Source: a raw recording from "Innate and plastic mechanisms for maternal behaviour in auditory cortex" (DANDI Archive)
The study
The authors imaged calcium in excitatory or inhibitory neurons of the auditory cortex of female mice while playing pure tones, pup distress calls, or calls morphed to be faster or slower. They ask how much of the cortex's sensitivity to pup calls is innate and how experience with pups and oxytocin shape it.

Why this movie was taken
It is one of many recordings made before and after co-housing. This virgin female (C57BL/6) was co-housed with a mother and litter, tested for retrieval every 12 h, and imaged in vivo 24 h after she first retrieved pups. Calls with changed intervals between syllables were played; the session label names call 71b, listed as a prototype, and a series of numbers whose meaning is not explained. Sound times are not stored. One grey panel: two-photon imaging of a calcium indicator (type not recorded) in inhibitory neurons; brighter means more calcium, which rises with firing. About 0.26 s per frame; the clip is 58.62 s from the middle of a longer recording. Running mean of 5 frames (1.3 s) plus smoothing, so brief events are blurred in time; fine flicker is photon noise. No motion or bleaching correction. Scale not recorded; orientation may be rotated or mirrored.

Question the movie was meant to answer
Does the brightness of individual inhibitory neurons change while tempo-morphed pup calls are played, and if so in which cells and when?

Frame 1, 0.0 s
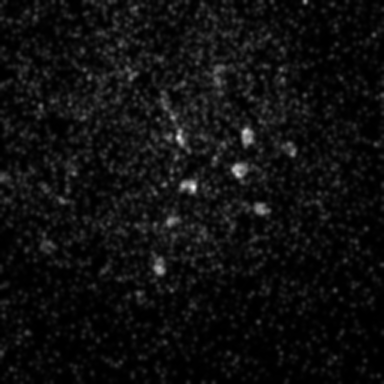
Inhibitory interneurons make up a sparse minority of auditory cortex, and here only they carry the calcium indicator, so roughly eight to ten cell bodies stand apart in tissue whose unlabelled excitatory neurons stay dark. When an interneuron fires, voltage-gated channels admit calcium and the indicator brightens within a fraction of a second, then fades as calcium is pumped out. Its GABA normally limits how strongly and how long excitatory neurons answer each syllable, so inhibition could help set which call tempos the cortex accepts. The experiment probes this in a virgin that has just begun retrieving pups, using calls with altered syllable intervals.

At this moment a central cluster gives the clearest signal: an oval cell, a rounder neighbour just below it, and a crescent-shaped soma beside them. Fainter cells surround these. A narrow, elongated bright body continues into a thin, beaded process, probably a dendrite leaving a soma partly out of the focal plane. One frame cannot separate ongoing firing from strong indicator expression or good focus, so these differences are only a baseline. The dim cells may be quiet, weakly labelled or out of plane, and without sound times I cannot say whether a call is playing.

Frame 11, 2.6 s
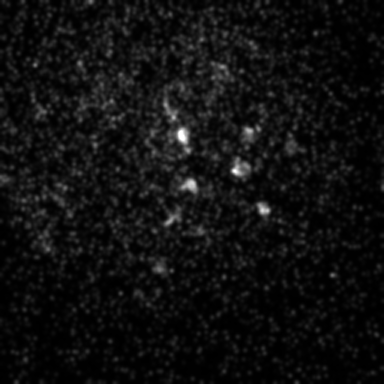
Calcium begins to diverge among the interneurons, probably because each fires on its own schedule, but slight tissue movement also contributes to one of them. The elongated cell more than doubles in brightness, filling out into a compact soma with its beaded process leaving one pole and a short stub at the other. This suggests a bipolar interneuron, although shape alone cannot name its subtype. The whole field slips sideways by about one pixel over the same seconds, far less than a soma's width, so this cell's rise probably mixes calcium entry with a better-placed section.

The other cells do not follow it. The lowest outer soma rises by about half until 1.3 s and the round cell by a quarter, while the oval cell peaks near 0.8 s and falls by a third, and the lowest cell loses almost half its signal, as expected when calcium is cleared after firing. The faint cell below the crescent-shaped soma looks like a slanted streak, but its brightness is flat; so few photons reach each frame that small changes of outline are not informative. No rise can be called a call response.

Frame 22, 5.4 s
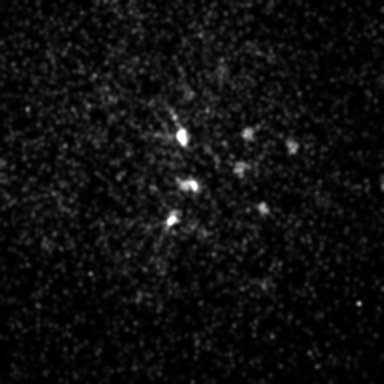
Several interneurons switch on while others switch off, most simply as separate calcium rises and decays in cells that stay in place. The streak-shaped cell climbs about two and a half fold over 2.5 s into a compact, bright soma. The crescent-shaped cell holds steady until about 4.6 s and then brightens by about 40%, and the outermost cell beside the cluster dips near 4.4 s before rising more than fourfold. Meanwhile the round cell, its dark centre probably an indicator-poor nucleus, loses about 40% of its signal, the lowest cell fades by more than half, and the lowest outer soma peaks at 3.3 s and then falls.

The elongated cell is brightest, peaking near 3.6 s, and shows its beaded dendrite, a fine sideways branch clear from about 4.1 s and a short lower process. It is therefore better described as multipolar. High calcium in the soma would make these thin branches easier to see; for this cell a small change of section could also contribute, since part of its rise comes as the tissue settles from its sideways slip. Staggered timing suits independent firing better than one shared movement, but no call response can be isolated.

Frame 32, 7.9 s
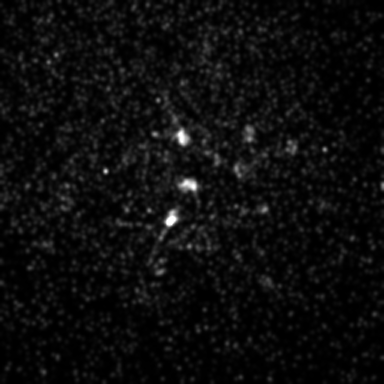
The streak-shaped interneuron stays active and its calcium signal now reaches a dendrite. Its soma climbs again from about 6.9 s to roughly a fifth above its level at 5.4 s, and a process from its lower pole becomes distinct from about 7.2 s and is long by 7.9 s. Growth would take far longer; spikes travelling back from the soma and admitting calcium along the dendrite would explain why the two brighten together. A small shift of the dendrite into the plane could add to it.

The neighbours keep separate schedules. The crescent-shaped and outermost cells both peak near 5.9 s, then fall, the outermost by half. The oval cell drops to about 40% by 6.7 s and recovers part of the way by 7.9 s, while the round cell rises briefly to 6.4 s and then loses half its signal. The multipolar cell dims by about a third to 6.4 s and partly recovers at 7.4 s. Falls over one to two seconds fit calcium clearance as firing slows. No response can be tied to a call.

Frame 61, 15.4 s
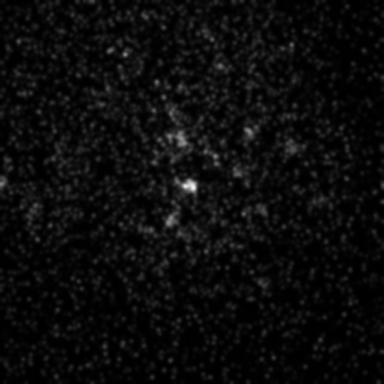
Activity subsides in most of the labelled interneurons while the crescent-shaped cell stays bright, so bleaching or a loss of excitation light across the field is unlikely. The streak-shaped cell peaks near 8.4 s, loses about 40% of its signal and most of its long process by 9.5 s, then declines more slowly to under a third by 15.4 s. A fast fall followed by a long tail suggests that strong firing ends and weaker firing continues, since calcium from one brief burst would usually clear sooner. The round cell is already down to a faint level by about 8.5 s and stays there.

The multipolar cell does not simply decline: it falls to less than half by 9.2 s, nearly doubles again by 10.2 s with its upper dendrite distinct, holds an intermediate level to about 13 s, and halves again by 15.4 s. The crescent-shaped cell and lowest outer soma also peak near 10 s, so a brief shared drive is possible, but movement could contribute to the multipolar cell. The outermost cell peaks later, near 12 s. No call response can be assigned.

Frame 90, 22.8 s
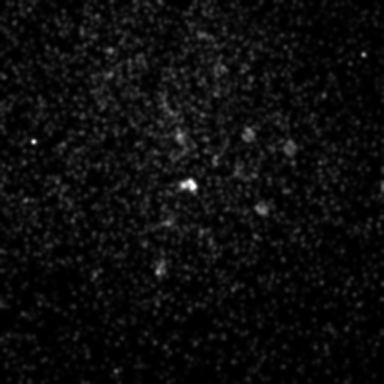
The interneurons pass through their quietest stretch, then several become active again one after another, as separate calcium rises would. The streak-shaped cell brightens by more than half to a peak near 17.1 s and fades to a faint remnant by 22.8 s, while the outermost cell makes a short rise of similar length at about 16.5 s. From about 18.5 s the lowest cell, seen at the start of the clip in the same place, switches on again: it climbs from almost nothing to its earlier brightness by 21 s, with a half-rise of about 1.5 s, and loses nearly half by 22.8 s. That seconds-long rise and fall suits a burst of firing followed by calcium clearance.

On the outer side, the lowest soma rises from about 18.5 s to 20.7 s and the oval cell to a peak near 21.8 s. The multipolar cell stays dim, lowest near 19.2 s, although its upper dendrite can still be made out at 16.6 and 21.5 s. The crescent-shaped cell stays brightest but sags by about a third by 21.5 s before recovering. No call response can be isolated.

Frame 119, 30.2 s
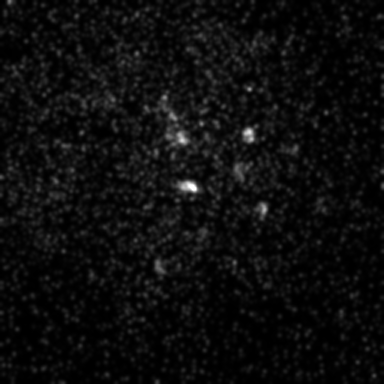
The interneurons continue with staggered calcium rises, and no two cells share the same course throughout. The lowest outer soma peaks first, near 24.1 s, then decays almost to darkness by 29 s and begins a steep new rise by 30.2 s. The streak-shaped cell has a weak maximum near 25.3 s and is the next to fall silent, lost by 30.2 s. The oval cell does the reverse: nearly dark at 25.3 s, it climbs from about 26 s and is one of the brightest outer somata by 30.2 s. A climb over four seconds suggests repeated firing or calcium building up rather than one spike. Opposite timing in separate cells is what independent firing would produce, so it need not mean that one inhibits another or that the tissue has moved.

The lowest cell fades by about 25.5 s and starts to return only at the very end. The multipolar cell is moderately bright from about 24.1 to 27.6 s, with its fine sideways branch distinct, then dims by almost half near 29.7 s before a small recovery. The crescent-shaped cell stays bright. No rise can be called a call response.

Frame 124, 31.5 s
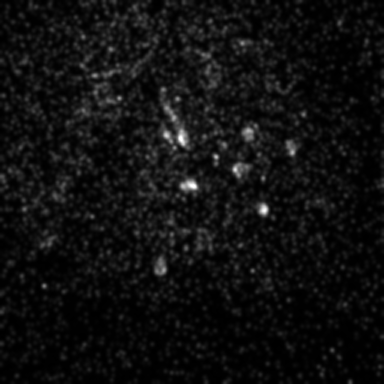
Many interneurons now become active almost together, the clearest shared event so far. Within about a second the multipolar cell, the lowest cell, the round cell, the lowest outer soma and the outermost cell all rise, roughly 1.5 to 3 fold, far more at once than their earlier staggered timing. Signal also spreads through the surrounding neurites: the multipolar cell's upper dendrite becomes nearly continuous, and from about 31.0 s long thin processes appear beyond it. They are too extensive to have grown in this time and are probably dendrites or axons of labelled interneurons, lit by calcium entry or brought better into view. The real onset could be faster, because the averaging window is itself 1.3 s.

Shared synaptic drive would explain the joint rise, and a sound, a whole-brain arousal change or a movement of the animal could each provide it. The field also slides by about one pixel at this moment, which fits a body movement and may help the neurites appear. It is not universal: the oval cell falls by a quarter after its earlier rise, and the crescent-shaped cell barely changes. Without sound times it cannot be called a call response.

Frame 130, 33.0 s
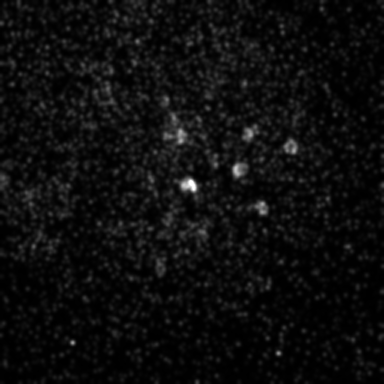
The shared rise breaks up, with each interneuron clearing its calcium at its own rate while two join late. The multipolar cell and the lowest outer soma peak first and fall, the multipolar cell to about half by 33.0 s, and the lowest cell drops by more than 60% in the same time. The long thin processes fade early, nearly gone by 32.3 s, and the multipolar cell's upper dendrite weakens with its soma. Thin neurites have much membrane for their volume, so they would be expected to clear calcium sooner than somata.

The outermost cell keeps rising to about 32.5 s, and the round cell beside the crescent-shaped cell stays high, both as rings with a dark centre, probably a nucleus that excludes the indicator. A ring is how such a cell looks when bright enough to resolve, so it need not mean a new depth. A faint bridge links the multipolar soma to the short process beside it, probably the sideways branch seen earlier. The crescent-shaped cell gains about a fifth. The staggered order suggests that cells were driven for different lengths of time; no call response can be isolated.

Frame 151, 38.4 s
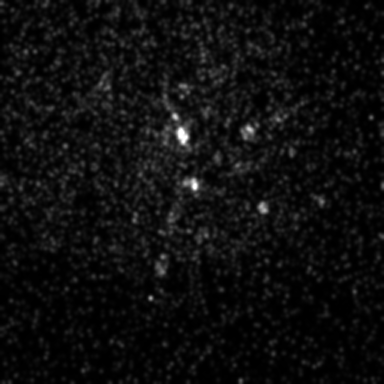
The multipolar interneuron becomes the brightest cell as the two that joined the earlier event last fall quiet. The outermost and round cells lose most of their signal over about four to five seconds, a smooth decline that fits firing slowing and calcium being cleared; the round cell holds until about 34 s before it goes. The multipolar cell is steady and moderate until about 37 s, then nearly doubles within about a second. Its soma and beaded upper dendrite are both distinct by 38.4 s. Calcium entry probably contributes, but the field slips by about a pixel at the same moment and this cell's brightness follows such slips more than its neighbours do, so it is a weak candidate for a pure firing event.

The lowest cell makes its own slow rise to a peak near 37.9 s. The oval cell dims by about 40% by 34.8 s, then doubles from about 37.5 s, as thin neurites faintly appear beyond it. The crescent-shaped cell peaks near 34.3 s and falls by about a third by 38.4 s, so it is not entirely steady. No call response can be isolated.

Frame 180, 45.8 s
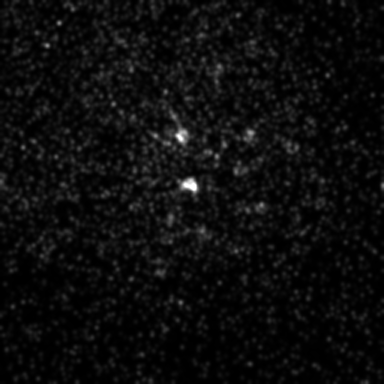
The crescent-shaped interneuron recovers and overtakes the multipolar cell as the brightest. It regains over half its signal by about 41 s, dips near 43 s and peaks again at 44.5 s, so its brightness rises and falls in waves of two to three seconds even though it never goes dark. Repeated bouts of firing on a high baseline would do this. The multipolar cell declines by about a quarter from its peak, with its upper dendrite and sideways branch visible intermittently; these processes are close to the photon noise, so their coming and going says little.

The streak-shaped cell makes two brief rises, near 40 s and 42.5 s, with a dip to half at 41.0 s between them, and is faint again by 45.8 s. Two calcium transients explain this simply, since other somata do not dip with it. The oval cell and lowest outer soma are bright near 40 s, then the first loses about half and the second two thirds by the end. A far outer soma, beyond the cluster, brightens weakly around 40 to 42 s. The quiet spreads, but no call response can be isolated.

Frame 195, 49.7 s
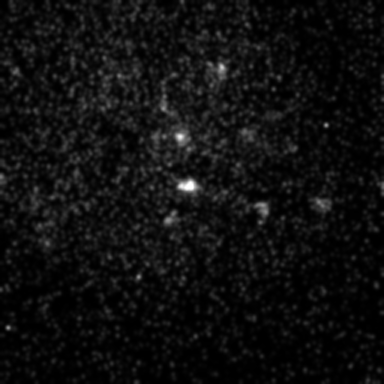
The field stays quiet until about 48 s, then a new set of interneurons begins to fire. The lowest outer soma, nearly dark at 48 s, rises more than threefold by 49.7 s. A far outer soma, well beyond the outermost cell and almost silent for most of the clip, climbs out of the background over the same time. It is a different neuron from the outermost cell, which fades. Two cells switching on from near darkness while neighbours dim is what separate calcium rises would produce.

The streak-shaped cell makes a modest rise by about 48 s, and the crescent-shaped cell gains a quarter near 49.0 s. The lowest cell fades and the round cell stays close to baseline. The multipolar cell dims by about a quarter after 48.4 s, and its soma looks rounder and more diffuse while only a bent stretch of its upper dendrite stays visible. The field slips by about a pixel in this second, so movement could contribute to that cell's change, although the fine dendrite is near the noise. No call response can be isolated.

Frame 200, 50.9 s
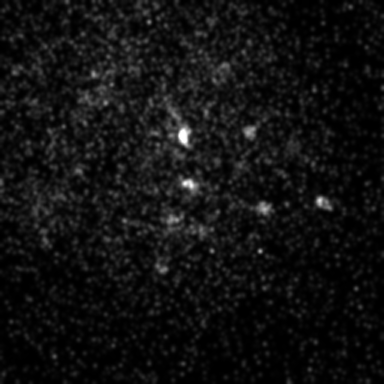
The newly active interneurons keep rising, and others join them within about a second. The far outer soma nearly doubles, to its highest level of the clip so far, and the lowest outer soma gains more slowly. The oval cell doubles and the lowest cell rises about fourfold from its minimum, so several separated somata are now climbing together; this again suggests a shared drive, from a sound, arousal or movement. The multipolar cell almost doubles, most steeply from 50.2 to 50.4 s, and its soma becomes compact and bright with a short lower stub. The tissue also slips back by about a pixel here, so its gain is the least certain.

The crescent-shaped cell does the opposite: it loses about a third of its signal over the same second, while the streak-shaped cell holds level. Falling calcium in one interneuron as others become active could reflect inhibition between interneurons, which is known in cortex, but one coincidence cannot show it. The round cell and the outermost cell remain near their dim baseline. No call response can be isolated.

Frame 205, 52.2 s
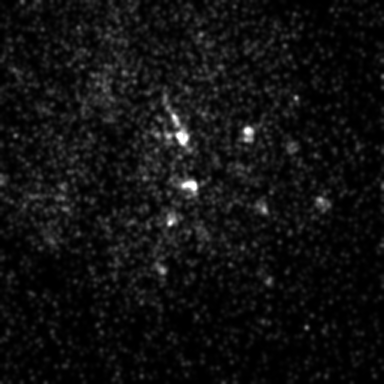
A second wave of calcium entry follows the first, in other interneurons and in a dendrite. The oval cell more than doubles in under a second, from about 51.5 s to its highest level of the clip so far. The crescent-shaped cell recovers by half, and the streak-shaped cell starts to climb. At the same time the multipolar cell's upper dendrite becomes much brighter near the soma, from 51.7 s to a distinct bright segment by 52.2 s, and its sideways branch strengthens. The change is far above the photon noise, and the soma rises slightly too. Spikes invading the dendrite, or local calcium entry driven by synapses, would both fit; a small change of section remains possible.

The cells that led the previous second decline: the far outer soma and the lowest outer soma each lose around 30%, as calcium clearance would produce. The lowest cell peaks near 52.0 s, and the outermost cell makes a small rise. The order suggests that interneurons were recruited one after another, not switched on and off by one shared movement. No call response can be isolated.

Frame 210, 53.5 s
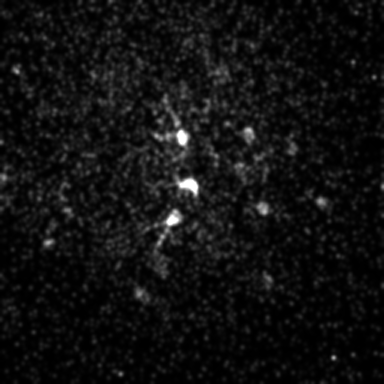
The streak-shaped interneuron fires strongly, and its calcium signal spreads into its dendrites. Its soma doubles within 1.3 s, a lower process appears at 52.7 s and is long and clear by 53.0 s, and a fainter sideways process follows by 53.2 s. The same pairing of a bright soma with the same lower process occurred at 7.9 s, and when the soma was dim between those times the process was not visible above the noise. Spikes travelling back into the dendrite are therefore the likeliest cause, although both structures entering the plane together is not excluded. The process runs toward the lowest cell, which is a separate soma.

Activity is high elsewhere too. The crescent-shaped cell gains another third and shows a thin lateral process, the lowest outer soma recovers, and the multipolar soma stays near its maximum while its dendrite loses its bright segment. The oval cell falls by about 40% from its brief peak, a decay that calcium clearance explains. Faint somata far from the cluster become visible from 53.0 s, so more weakly labelled or less active cells may have joined. No call response can be isolated.

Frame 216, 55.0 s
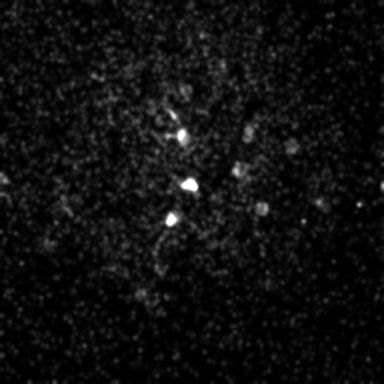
High activity continues, but the dendritic signal fades faster than the somatic one. The streak-shaped soma peaks near 54.0 s and is still as bright as at 53.5 s by 55.0 s, while its lower dendrite has lost about half its signal. Calcium clears faster from thin dendrites because they have more membrane for their volume, so this difference is compatible with back-propagating spikes earlier; a slight change of section could do the same. The curved remainder still leads toward the faint lowest cell.

The round cell beside the crescent-shaped cell, quiet until about 53 s, doubles its signal by 55.0 s in a steady climb. The crescent-shaped cell stays near the top of the display range, which hides any further rise. The multipolar soma holds until about 54.3 s and then dims by about a fifth; its upper dendrite is reduced to a bright segment away from the soma. The oval cell loses about a third of its signal and the outermost cell peaks briefly near 54.3 s. Faint rings near the upper dendrite are probably weakly labelled somata with dark nuclei. No call response can be isolated.

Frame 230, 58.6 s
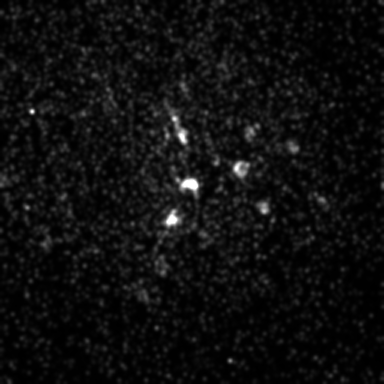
The clip ends with several interneurons still active and on separate schedules. The round cell beside the crescent-shaped cell keeps brightening to about 56.8 s, almost twice its level at 55.0 s, and stays high as a ring, probably around a nucleus that excludes the indicator. The lowest outer soma peaks near 56.3 s and halves within about 1.3 s. The streak-shaped cell dips by about a third to 56.3 s and then climbs back, so two bouts of firing are likely. The crescent-shaped cell remains brightest, near the display limit, with its thin descending process visible by 58.6 s. The multipolar soma falls by about a quarter while its upper dendrite brightens near the soma by 58.1 s; local dendritic calcium or a small shift of section could each explain that.

Over the clip, individual interneurons do change brightness, most of them several fold, with rises and decays of one to several seconds and little common timing. Seconds-long calcium transients explain most of this better than movement, which is under about a pixel and a half and clearly tracks only the multipolar cell. Without sound times, none can be called a response to the morphed calls.

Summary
Interneurons are the only labelled cells here; their GABA normally limits how strongly and how long excitatory neurons answer sound. Firing admits calcium and brightens the indicator. Most of these cells brighten and fade several fold over one to several seconds, each largely on its own schedule. They keep the same place and width when dim as when bright, and their flickering outlines are no larger than photon noise would give, so calcium is the likeliest source of most changes. The tissue slips sideways by about one pixel, far less than a soma's width; only the multipolar cell's brightness clearly follows it. Small depth shifts cannot be excluded.

By 15.4 s most cells are dim while the crescent-shaped cell stays bright, which argues against field-wide bleaching. Near 31.0 s five cells and the surrounding neurites rise together, more than independent timing would predict. Between 49 and 54 s cells are recruited in sequence: a far outer soma at 50.9 s, the oval cell at 52.5 s and the streak-shaped cell, with its dendrite, at 53 to 54 s. The round cell beside the crescent-shaped cell follows from 54.3 to 56.8 s.

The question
The movie answers the first half and not the second. Individual inhibitory neurons do change brightness. The round cell is bright at 0 to 3 s, dim from 8 to 30 s, bright again at 31 to 34 s, dim from 37 to 53 s and bright to the end. The streak-shaped cell is bright at 5 to 9 s and 53 to 59 s; the lowest cell peaks at 0, 21, 31, 38 and 52 s; the oval cell is strongest at 52.5 s. The crescent-shaped cell varies about twofold and never goes dark. These are probably calcium changes. Without sound times, the movie cannot show whether any cell responds to calls or their tempo, and such rises could be spontaneous.

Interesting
1. The streak-shaped soma and its lower dendrite brighten together near 8 s and 53 s, and the process cannot be told from noise when the soma is dim. Back-propagating spikes would explain this, and faster clearance from a thin dendrite would explain why it fades first. Confidence in a calcium event is moderate. A calcium-independent red label imaged at the same time would separate calcium from movement.

2. The joint rise near 31 s comes with a slip of about one pixel, and small slips recur at 38 and 48 to 51 s. A body movement or arousal, perhaps triggered by calls, could drive both; in auditory cortex, somatostatin and other neurons relate to arousal in mixed ways (PMC10216262). I am fairly sure of the joint rise, but not of its cause. Video of face and body, pupil tracking and sound times would test this.

3. The crescent-shaped interneuron keeps a high signal throughout. It could fire tonically or simply express more indicator. Confidence in tonic firing is low. Targeted electrical recording with simultaneous imaging, then staining for subtype markers such as parvalbumin or somatostatin, could decide.

